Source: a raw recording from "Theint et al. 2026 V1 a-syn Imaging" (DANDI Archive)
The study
Lewy body dementias involve alpha-synuclein aggregates in cortical neurons and impaired visual perception. The authors inject primary visual cortex (V1) of Thy1-jRGECO1a mice with alpha-synuclein pre-formed fibrils, which seed aggregates, or a control solution, and image the awake mice through a cranial window over the following months.

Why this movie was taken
It is one of many recordings of spontaneous or visually evoked activity; nobody chose it for what it shows, and it may be uneventful. Awake, head-fixed mouse 973, upper layers of V1, 6 months after injection; the file does not say fibrils or control. jRGECO1a brightens when neurons and their processes fire; it does not report aggregates. Left: fluorescence, fixed contrast. Right: same field, rise above each pixel's 30th percentile in the clip, black 0% to white +60%; faint flickering grain is photon noise. By protocol, gratings in one of 8 directions were shown for 1 s to the opposite eye, with 3 s of gray between; onsets and directions are not in the file. The clip is a 59.6 s excerpt, 150 frames, 0.4 s apart, each averaging 4 raw frames (10 Hz). Frames were rigidly aligned; depth motion remains. Pixels 1.1 µm.

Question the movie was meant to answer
Which cells or processes, if any, change in brightness while gratings are shown, when, and how strongly?

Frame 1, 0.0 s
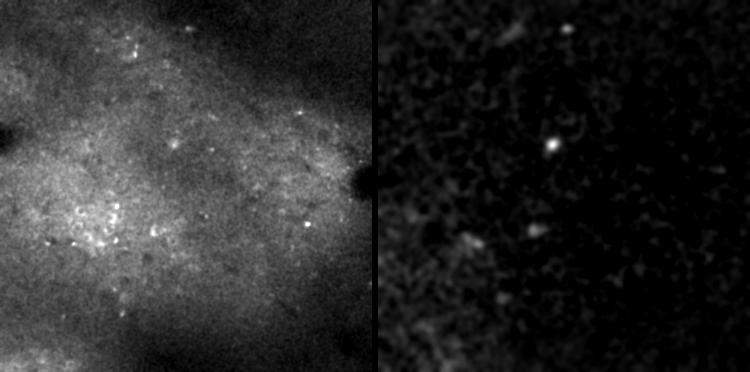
This is the upper layers of an awake mouse's visual cortex, where pyramidal-cell dendrites and axons carrying jRGECO1a mesh into a dense neuropil. Spikes and strong synaptic input let calcium into these processes, and the sensor brightens within a fraction of a second and fades over roughly a second or less. In V1, many neurons prefer particular grating orientations or directions, so each grating should recruit only a subset. The experiment asks whether that recruitment survives months after fibril or control injection; this mouse's group is unknown.

The neuropil is diffusely labelled, with few clear cell bodies. The dark round gaps at the edges are probably blood vessels, and the broad dark zones may be vessel shadow or tissue outside the labelled layer. The compact bright puncta, clustered in one patch, could be processes, sensor accumulated in lysosomes (known for jRGECO1a) or lipofuscin; they cannot be read as synuclein aggregates.

At the moment the network is mostly quiet. One small structure near the centre is close to or above 60% over its baseline, probably a dendrite or small soma caught mid-transient, and a few others are weakly raised. Depth motion could contribute, although the brightest isolated punctum shows no rise. Whether a grating is on cannot be told.

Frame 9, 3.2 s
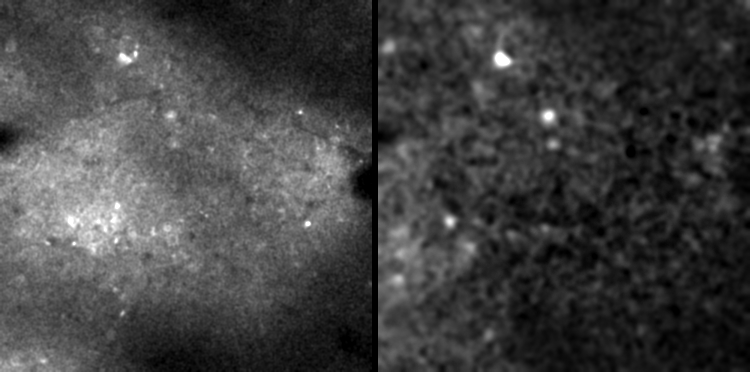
Individual neuronal processes are firing one after another, and then the neuropil brightens as a whole. The structure near the centre loses most of its rise by 0.8 s, partly regains it at 1.2–1.6 s and is quiet by 2.0 s, so it probably produced two calcium transients rather than one slow decay. Others flare near +60% from 0.4 to 1.2 s and, within the puncta patch, at 2.4 s, each while its neighbours stay dim. Such brief, separate signals fit spikes in apical dendrites crossing the plane, or in small somata, better than movement of the whole tissue. None can be assigned to a cell.

At 2.8 s the neuropil jumps within one frame, and at 3.2 s it stands about 12% above its resting level, most in the left part. Meanwhile a structure beside the upper puncta reaches at least +60%, another lights up just above the central one, and the central one rises again, more weakly. Shared synaptic drive, from a grating or arousal, could do this. However, a thin dark line, probably a vessel, appears, the puncta patch changes, and so does the fine texture between active structures, so the tissue has also shifted in depth. One episode cannot establish a visual response.

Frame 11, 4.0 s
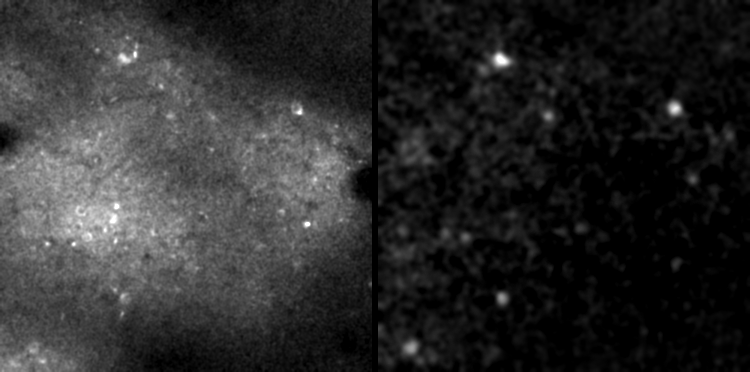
The shared neuropil signal has collapsed, while a few separate structures stay active or take over. The diffuse rise drops from about 12% at 3.2 s to below 5% at 3.6 s and about 2% at 4.0 s. In Thy1-jRGECO1a mice the sensor halves in about 0.11–0.18 s after visual responses in V1 (PMC6181368), so ending the common input could by itself empty the neuropil this fast. The patch of puncta also sharpens into small rings by 4.0 s as the dark line shortens, so the tissue is returning in depth as well, and the two causes cannot be separated here.

The structure just above the centre declines stepwise over 0.8 s, as expected for calcium clearance, while the one beside the upper puncta stays near or above +60%, suggesting sustained firing or an altered focus. At the upper right, a ring beside a persistent punctum brightens abruptly at 4.0 s. Its dim centre suggests a small soma with sensor excluded from the nucleus, so some of the "processes" may be cell bodies. This could be a spike burst or the cell moving into focus; its decay should help tell. Two weaker structures also rise near the lower left. This sparse recruitment cannot be tied to a grating.

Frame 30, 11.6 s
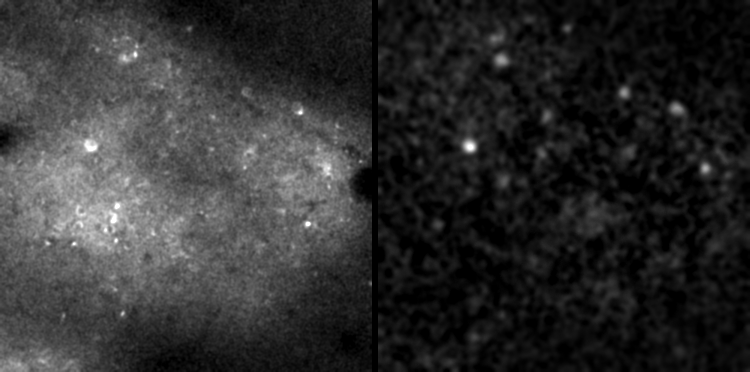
Different small sets of neurons take turns being active, then the network falls nearly silent before a new set fires. The ring at the upper right has lost its rise by 4.4 s, which fits a brief calcium transient, and it brightens again, more weakly, at 11.6 s, so this probable soma seems to be active repeatedly.

At 6.4 s, a ring within the puncta patch nears +60% as the neuropil jumps by about 10% within one frame; a weaker neuropil rise then lasts until 8.0 s. Some of those "puncta" are therefore probably small active somata, not only stored sensor or lipofuscin. The structure near the centre, the one active at 0.0 s, fires again from 7.2 to 8.4 s and nears +60%. This onset comes 4 s after its weak rise at 3.2 s, and a faint one at 11.2 s repeats the interval, so it is worth watching as a possible grating response. The tissue texture also changes slightly at 7.6–8.0 s, so a small depth shift may contribute.

At 9.2 and 10.4 s, activity is almost absent while the puncta stay visible, so lower shared input explains this better than complete loss of focus. At 11.6 s, a rounded cell-like body above the patch flares alongside several weaker structures. This could be grating-driven or spontaneous: the broad rises do not yet establish the 4 s stimulus rhythm.

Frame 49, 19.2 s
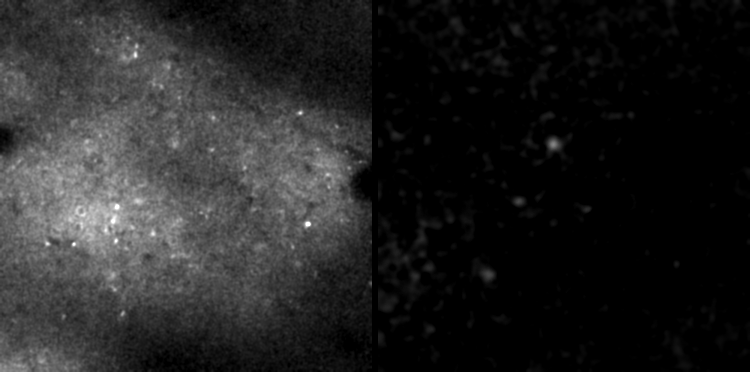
Shared drive to the neuropil rises and then falls away, while single neurons fire briefly in turn. The flare above the puncta patch is over by 12.8 s, as expected for a short transient, and a ring beside the right-hand vessel has meanwhile reached at least +60% at 12.4 s. By 12.8 s the middle and lower neuropil has brightened, and several cell-like structures are active together.

One of these, a ring just right of the puncta patch, climbs from about +30% at 12.8 s to at least +60% at 14.0–14.4 s and is gone by 15.2 s. Its dim centre fits a soma with sensor excluded from the nucleus, so this is probably a spike burst.

By 16.8 s the network is nearly quiet, although the isolated punctum on the right stays bright, arguing against gross loss of focus. A structure beside the patch peaks near +60% at 17.2 s, rises again more weakly at 18.0 s and is quiet by 19.2 s. The central structure is active from 15.2 to 16.0 s, near +60%, and again, more weakly, at 19.2 s. With 3.2, 7.2 and 11.2 s, five of its onsets, some of them weak, now fall 4 s apart, as the stimulus cycle predicts. This makes it the best candidate for a grating response, although a small brain movement at each grating could imitate it.

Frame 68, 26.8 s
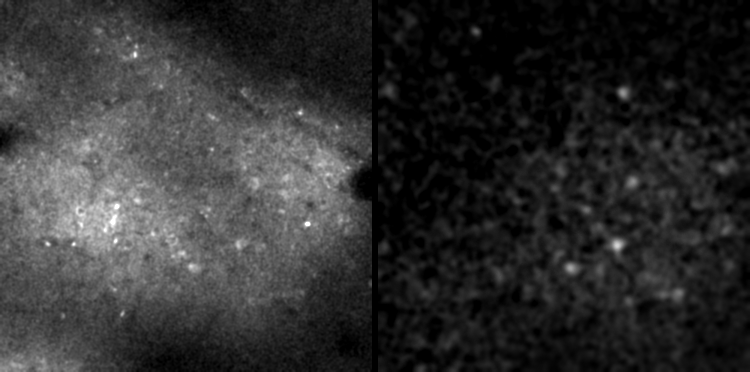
The network passes through two episodes of shared drive, separated by near silence, and each recruits different neurons most strongly. At 20.4 s the neuropil brightens modestly while a rounded, probable soma near the centre reaches about +60%; by 21.6 s it has faded and the ring beside the right-hand vessel, active at 12.4 s, flares instead, its dim centre again suggesting a soma with sensor excluded from the nucleus. The upper-right ring is active again at 20.4 s. From 22.0 to 22.8 s the ring just right of the puncta patch fires as strongly as at 14.0 s, reaching at least +60%, joined at 22.4 s by the vessel-side ring.

At 23.2–24.4 s activity collapses, but the isolated punctum on the right stays bright, so lower input is likelier than gross defocus. By 25.6 s the neuropil rises again, most on the right, and a cell-like structure below it, also active at 21.2 s, strengthens by 26.8 s. A neighbour, weakly active at 20.4–21.6 s, is stronger at 26.4–26.8 s.

The broad rises at 3.2 and 12.8 s have no match whole 4 s cycles later, at 19.2 and 16.8 s, so arousal or spontaneous activity probably contributes. The central structure is barely above grain at 23.2–23.6 s; if that grating drifted in a direction it does not prefer, this would not contradict visual locking.

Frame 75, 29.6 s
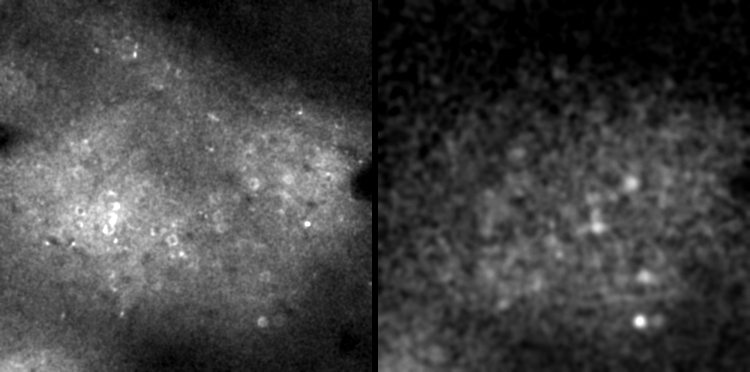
The neuropil falls nearly silent and then receives its strongest shared drive so far. The cells active at 26.8 s lose almost all their rise by 27.2 s, which fits brief firing: in this mouse line jRGECO1a halves in about 0.11–0.18 s (PMC6181368).

Through the lull, the central structure stays near +55% at 27.2–27.6 s, weakens by 28.0 s and is gone by 28.8 s. With its surroundings dim, this fits a burst of spikes in one small soma or dendrite. Its onset comes 8 s after the one at 19.2 s, two whole stimulus cycles, which strengthens the case that gratings drive it.

From 29.2 s the neuropil rises, and by 29.6 s it stands about 13% above rest and several rings stand out, the strongest a probable soma at the lower right near +60%. Another, below and right of centre, was also raised at 26.8 s. The fine texture between active structures does not change, so no depth shift is detectable and renewed firing is the simpler reading. The rise follows the one at 25.6 s by 4 s, compatible with gratings but not proof; arousal could also drive cortex this broadly.

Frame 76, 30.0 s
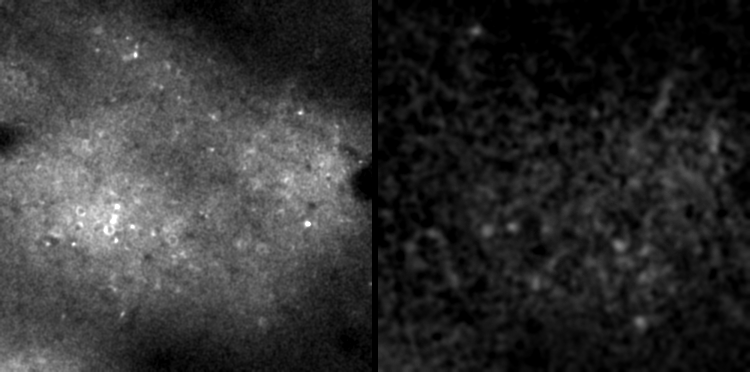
The shared drive ends, and most of the network's calcium signal clears within 0.4 s. The neuropil falls from about 13% to 5% above rest, and the rings on the right lose most of their rise together. With a sensor half-decay of 0.11–0.18 s in this mouse line (PMC6181368), such a fall is expected when common input stops. The fine texture between active structures stays the same, so no depth shift is detectable. The rings dim in raw fluorescence too, but this is the same calcium signal and not separate evidence of refocusing.

The lower-right probable soma keeps a weaker rise, from near +60% to about +25%, the stepwise loss expected of calcium clearance. A few other small structures are modestly raised, two of them just right of the puncta patch, and a faint streak at the upper right may be an active process. The neuropil has not returned to rest, so a weaker drive probably continues. The isolated punctum barely changes, as expected for stored sensor that reports little calcium.

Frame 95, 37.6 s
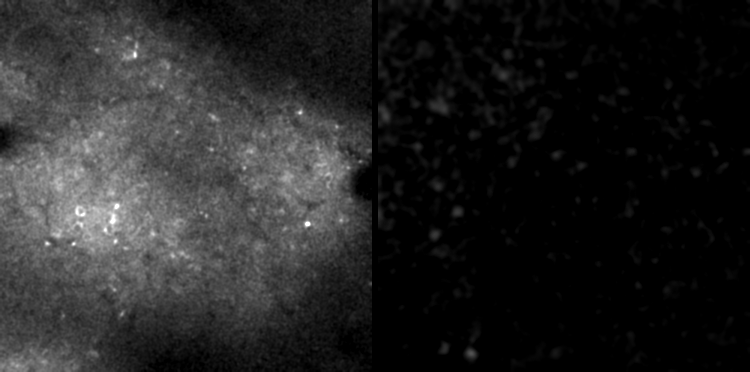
Individual neurons fire in brief, separate bursts, among two strong neuropil rises and a weaker third. At 30.4 s a ring near the upper right flares and is dim by 30.8 s. At 31.2 s the ring beside the right-hand vessel reaches about +60% while its surroundings stay dark, and most of its rise is gone by 31.6 s: good evidence for a spike burst in one soma, the one also active at 12.4 and 21.6 s.

At 32.4 s the neuropil rises by about 10% and two neighbouring cells just right of the puncta patch flare together; the lower is the ring active at 14.0 and 22.4 s. By 33.6 s both have faded, while the body below and right of centre and a structure beside the upper puncta flare at 33.2 s. A second broad rise, again about 10% and strongest on the left, peaks at 34.8 s with several small structures active, and has faded by 36.0 s. A modest rise on the right follows at 36.4 s.

Broad rises at 29.6, 32.4, 34.8 and 36.4 s are too closely and unevenly spaced for a single 4 s cycle, so spontaneous or arousal-driven input probably dominates. The central structure stays silent at 31.2 and 35.2 s, when its rhythm would place it; direction preference could explain that. By 37.6 s most of the field is near or below baseline with no detectable depth shift, so activity has probably fallen.

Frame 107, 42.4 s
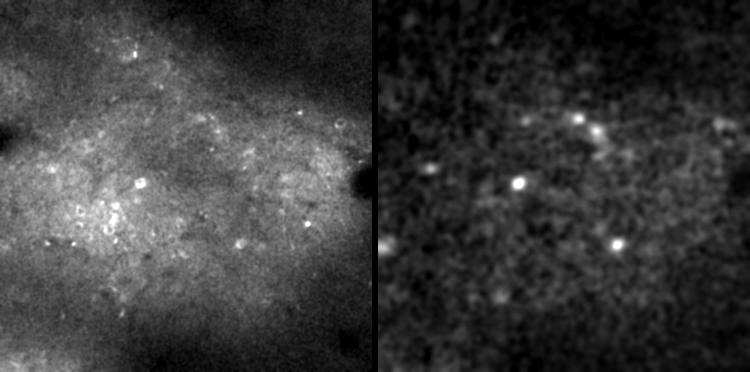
Small neurons or processes fire in overlapping bursts, then a broad neuropil rise arrives with several cells firing at once. At 38.8 s a cell-like body above the puncta patch flares alone, above +50%. The central structure is weakly active at 38.4 s and again from 39.2 to 40.4 s, while its upper neighbour peaks at 39.2 s, so their firing is related but not identical. The 39.2 s onset comes 12 s after the one at 27.2 s, again a whole number of stimulus cycles. The structure beside the upper puncta builds to a rounded, cell-like patch around 40.8 s and is still raised at 41.6 s in an otherwise nearly silent field, good evidence for its own calcium transient.

A cell-like body below and right of centre nears +60% at 40.8 s, has no clear rise at 41.6 s, and reaches about +60% again at 42.4 s, alongside a ring beside the puncta patch, probably a soma. Two neighbours above and right of centre also reach nearly +60%, and a small structure at the upper-right edge of the neuropil rises weakly. The tissue texture is unchanged at 42.4 s, so these are probably spike bursts on top of shared input. The body's flares, 1.6 s apart, cannot both follow grating onsets, and this broad rise adds to the uneven spacing of the earlier ones, so shared drive is not visibly locked to gratings.

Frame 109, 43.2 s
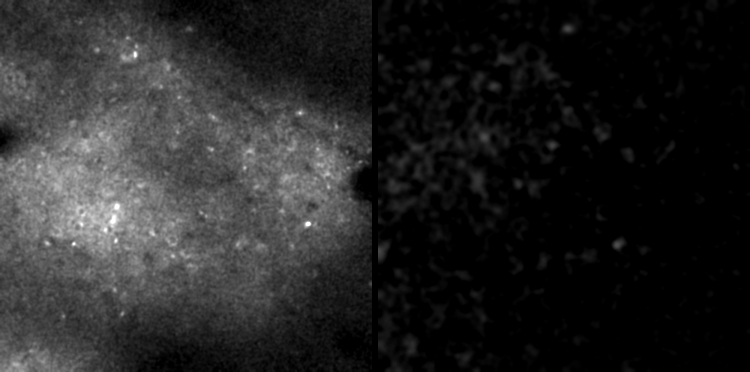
The calcium transients of the strongest cells decay, and the network then falls nearly silent. By 42.8 s the ring beside the puncta patch and the cell-like body below and right of centre have dropped from about +60% to about +40%, while several patch rings stay visible. With the plane held, that favours real spike bursts followed by calcium clearance. Above and right of centre, one neighbour has lost most of its rise while the other keeps more, so their signals do not decline together. The broad neuropil rise also dims, from about 10% to 4% above rest.

At 43.2 s most of the right side falls to or below baseline, leaving only a weak rise on the left and a trace in the body below and right of centre. Patch rings and the dark gaps between structures remain recognisable and the tissue texture is unchanged, so this darkness probably reflects low activity, not a new focal plane. The central structure is silent too, although its 4 s rhythm would allow a response here. The fall cannot be timed to a grating's end.

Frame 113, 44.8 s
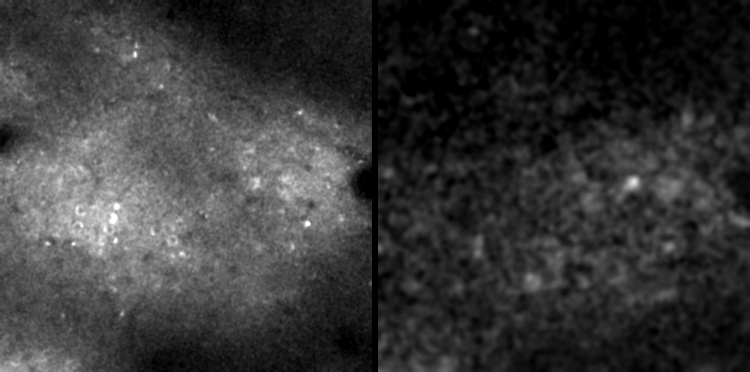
The network passes through a lull, then small structures fire in turn as a broader neuropil rise builds. Patch rings remain visible at 43.6 and 44.0 s, when almost nothing is raised, so low activity explains this lull, as at 43.2 s.

Just below the isolated punctum, a small process or soma brightens faintly at 44.0 s, strongly at 44.4 s and is fading at 44.8 s, as expected for a brief calcium transient. A cell-like body farther up, in the right-hand neuropil, is not raised at 44.4 s but reaches about +50% at 44.8 s; it also stands out in raw fluorescence, probably from a fresh spike burst.

The rise across the middle and lower neuropil, about 9% above rest, suggests shared input, and no depth shift is detectable with it. It falls on the same beat as those at 32.4 and 36.4 s, but the rises at 34.8 and 42.4 s do not, so visual locking of the shared signal remains unproven.

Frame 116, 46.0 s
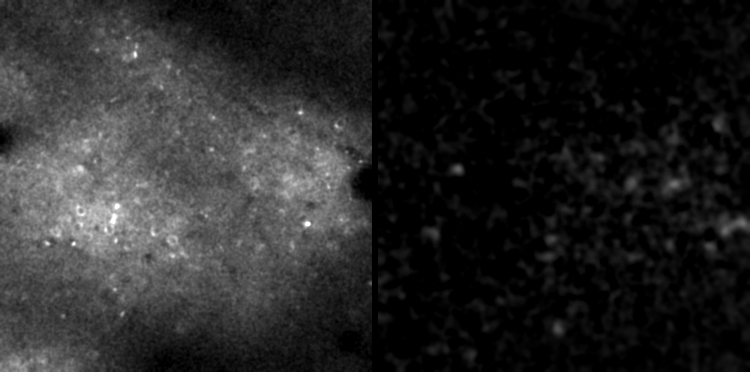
Individual neurons keep firing in turn while shared drive arrives in two short pulses. The broad rise at 44.8 s, about 9% above rest, is nearly gone at 45.2 s, returns almost as strongly at 45.6 s and has vanished by 46.0 s. jRGECO1a halves in about 0.11–0.18 s in this mouse line (PMC6181368), so two pulses of input less than 1 s apart can produce this, and the tissue texture shows no depth shift. The body in the right-hand neuropil dims, partly recovers and dims again with the neuropil, as expected if it shares that input.

Local firing adds to this just below and right of the patch: a small structure flares at 45.2 s while its surroundings are dim, then the ring next to it, probably a soma, brightens at 45.6 s and fades. Another structure on the right nears +60% at 45.6 s and is much weaker at 46.0 s, a brief transient. One small structure above the patch holds a modest rise through 46.0 s. This staggered recruitment does not show a common grating response.

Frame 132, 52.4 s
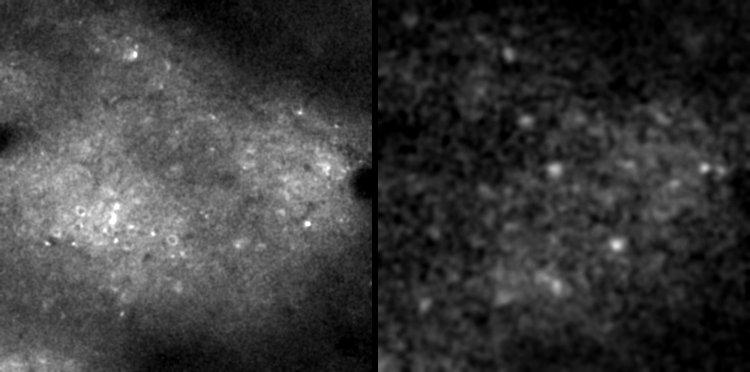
Small neurons fire in a shifting sequence, peaking in a strong, sparse burst before a broad neuropil rise. At 47.2 s a ring below the centre, probably a soma, nears +60% as the central structure above it brightens to about +45%; both are no longer clearly raised at 48.0 s, when the ring just right of the patch is active instead. The central structure's onset again fits its 4 s rhythm, 8 s after the one at 39.2 s. The small structure at the upper-right edge, seen at 42.4 s, is raised at 49.2 s.

At 50.0 s the central structure fires off that rhythm. At 50.4 s four separate cell-like structures flare together, while the neuropil rises only modestly. At 51.2 s only the body near the right-hand vessel remains strongly raised, so its firing or calcium outlasts the others, which have cleared as quickly as jRGECO1a allows; no depth shift is detectable.

The central structure is active again at 52.0 s, also off its rhythm. By 52.4 s the body near the vessel has weakened, while the one below and right of centre, strong at 50.4 s but not raised at 51.2 s, is active again amid a broad rise about 10% above rest. The 50.0 and 52.0 s flares show that the central structure also fires without a grating onset, or that its apparent rhythm is partly chance.

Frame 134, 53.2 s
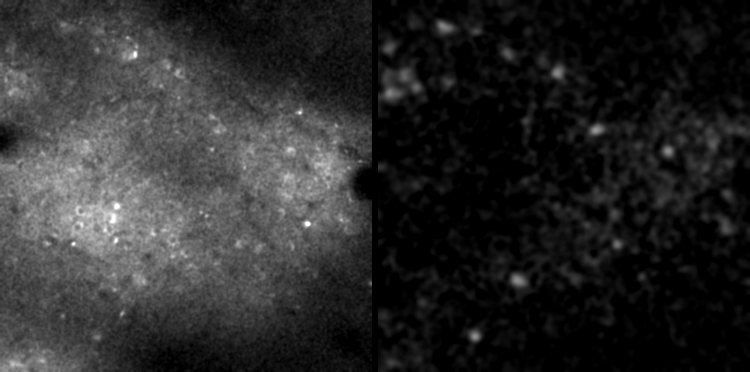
A few neurons' calcium transients decay as others begin, while the shared neuropil drive ends over about 0.8 s. The body below and right of centre fades stepwise, from about +45–50% at 52.4 s to a weak rise at 53.2 s, as expected for calcium clearance after a spike burst. The central structure has lost its rise by 52.8 s, and the body near the right-hand vessel by 53.2 s.

Two structures above and right of centre appear at 52.8 s, and the stronger remains raised at 53.2 s, as does one near the upper-left edge. A small structure near the lower edge strengthens over the same interval. Lasting over two frames, these are better candidates for real firing than those seen only at 53.2 s.

The neuropil falls from about 10% above rest at 52.4 s to 7% and then 2%. By 53.2 s most of the left side is at or below baseline, while a small cluster at the upper-left edge brightens together, perhaps through local shared input. The tissue texture is unchanged, so no shift or tilt of the plane is detectable and the fall probably reflects declining input. It cannot be timed to a grating's end.

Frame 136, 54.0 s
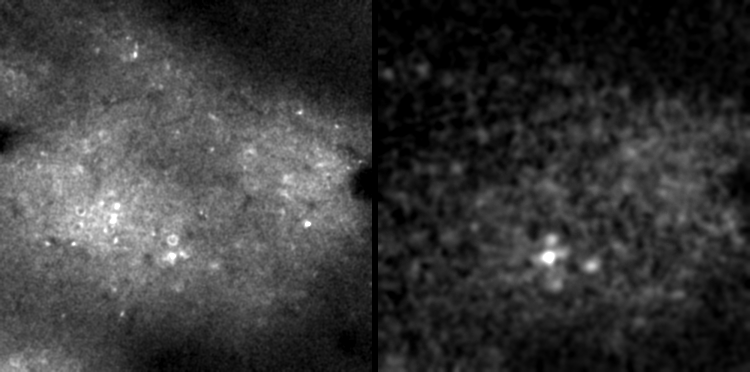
A tight group of neighbouring cells or processes just right of the puncta patch fires together at 54.0 s, on top of a broad neuropil rise that begins at 53.6 s and reaches about 10% above rest. The strongest structure reaches at least +60%, the ring directly above it, the probable soma active at 14.0, 22.4, 45.6 and 48.0 s, rises to about +45%, and two others flank them. That ring was already faintly visible at 53.6 s with only a weak rise, and many patch puncta hold steady, so spike bursts explain this better than refocusing. Shared local input could recruit such neighbours, or some could be parts of one cell.

The two structures above and right of centre and the one near the lower edge lose their rise by 53.6 s along with most of the upper-left cluster, a normal clearance time for jRGECO1a. The new burst comes 1.6 s after the 52.4 s rise, so it does not support a 4 s rhythm in the shared signal.

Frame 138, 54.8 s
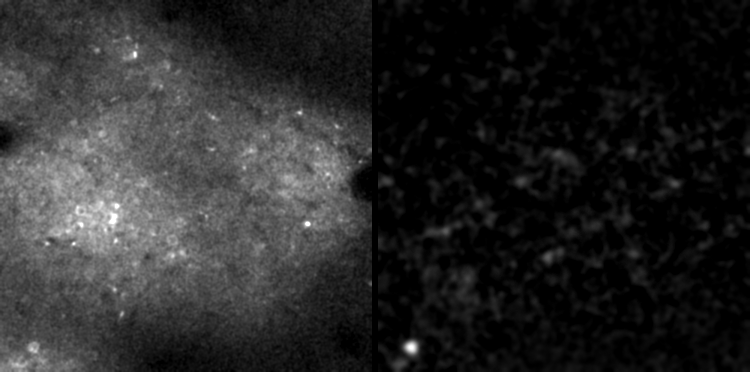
The local burst beside the puncta patch decays as a separate probable soma near the lower-left edge becomes active. The burst's strongest structure weakens stepwise, from at least +60% at 54.0 s to a faint rise at 54.8 s, as expected for calcium clearance after spikes. Its flanking neighbours lose their rise by 54.4 s, so the group does not decay as one unit, which slightly weakens the idea that they are parts of one cell.

The lower-left ring flares at 54.4 s and stays near +60% at 54.8 s, while its smaller neighbour fades. Its persistence as the surroundings dim favours a spike burst; a structure at the same place was weakly active at 3.6–4.0 s. A structure near the right-hand vessel flares only at 54.4 s.

The broad neuropil rise collapses from about 9% above rest to nothing by 54.8 s, a fall that clearance of jRGECO1a can explain once shared input stops. The tissue texture at 54.8 s is unchanged, so depth movement need not be involved. The fall cannot be timed to a grating's end.

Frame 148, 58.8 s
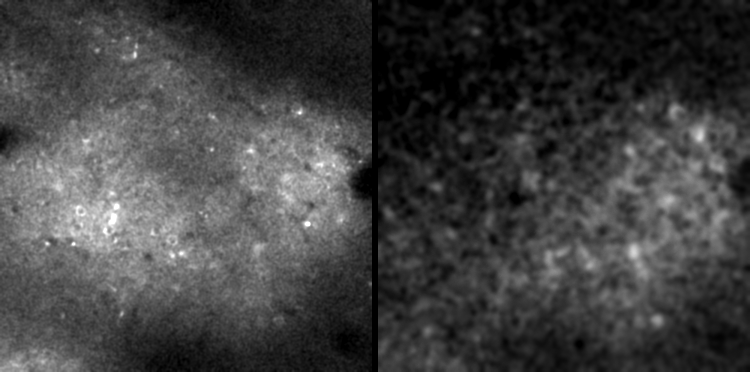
The network sinks into its quietest state yet, and shared drive then probably builds, strongest in the right-hand neuropil. The central structure is only weakly raised at 55.2 s, although this is 8 s after 47.2 s and so on its rhythm. The lower-left probable soma has lost its rise by 55.6 s, when the upper-right ring flares alone; that ring is weak at 56.0 s and barely detectable at 56.8 s, a good match to a brief calcium transient. At 56.4–56.8 s the neuropil drops 10–14% below its usual resting level and almost nothing is raised except one small structure below the puncta patch. Patch rings remain visible and the tissue texture is unchanged, so low activity explains this lull better than defocus.

A modest rise appears at 57.6 s, when the body below and right of centre is active again, shrinks toward the right by 58.0 s, and is broad and stronger by 58.8 s, about 12% above rest. Several structures near the right-hand vessel and a different one close to that body, which is itself no longer distinct, then stand out. The left patch ring persists and the texture changes little, favouring shared input.

The silence at 56.4–56.8 s, after a whole series of unevenly spaced rises, gives the shared signal no 4 s rhythm.

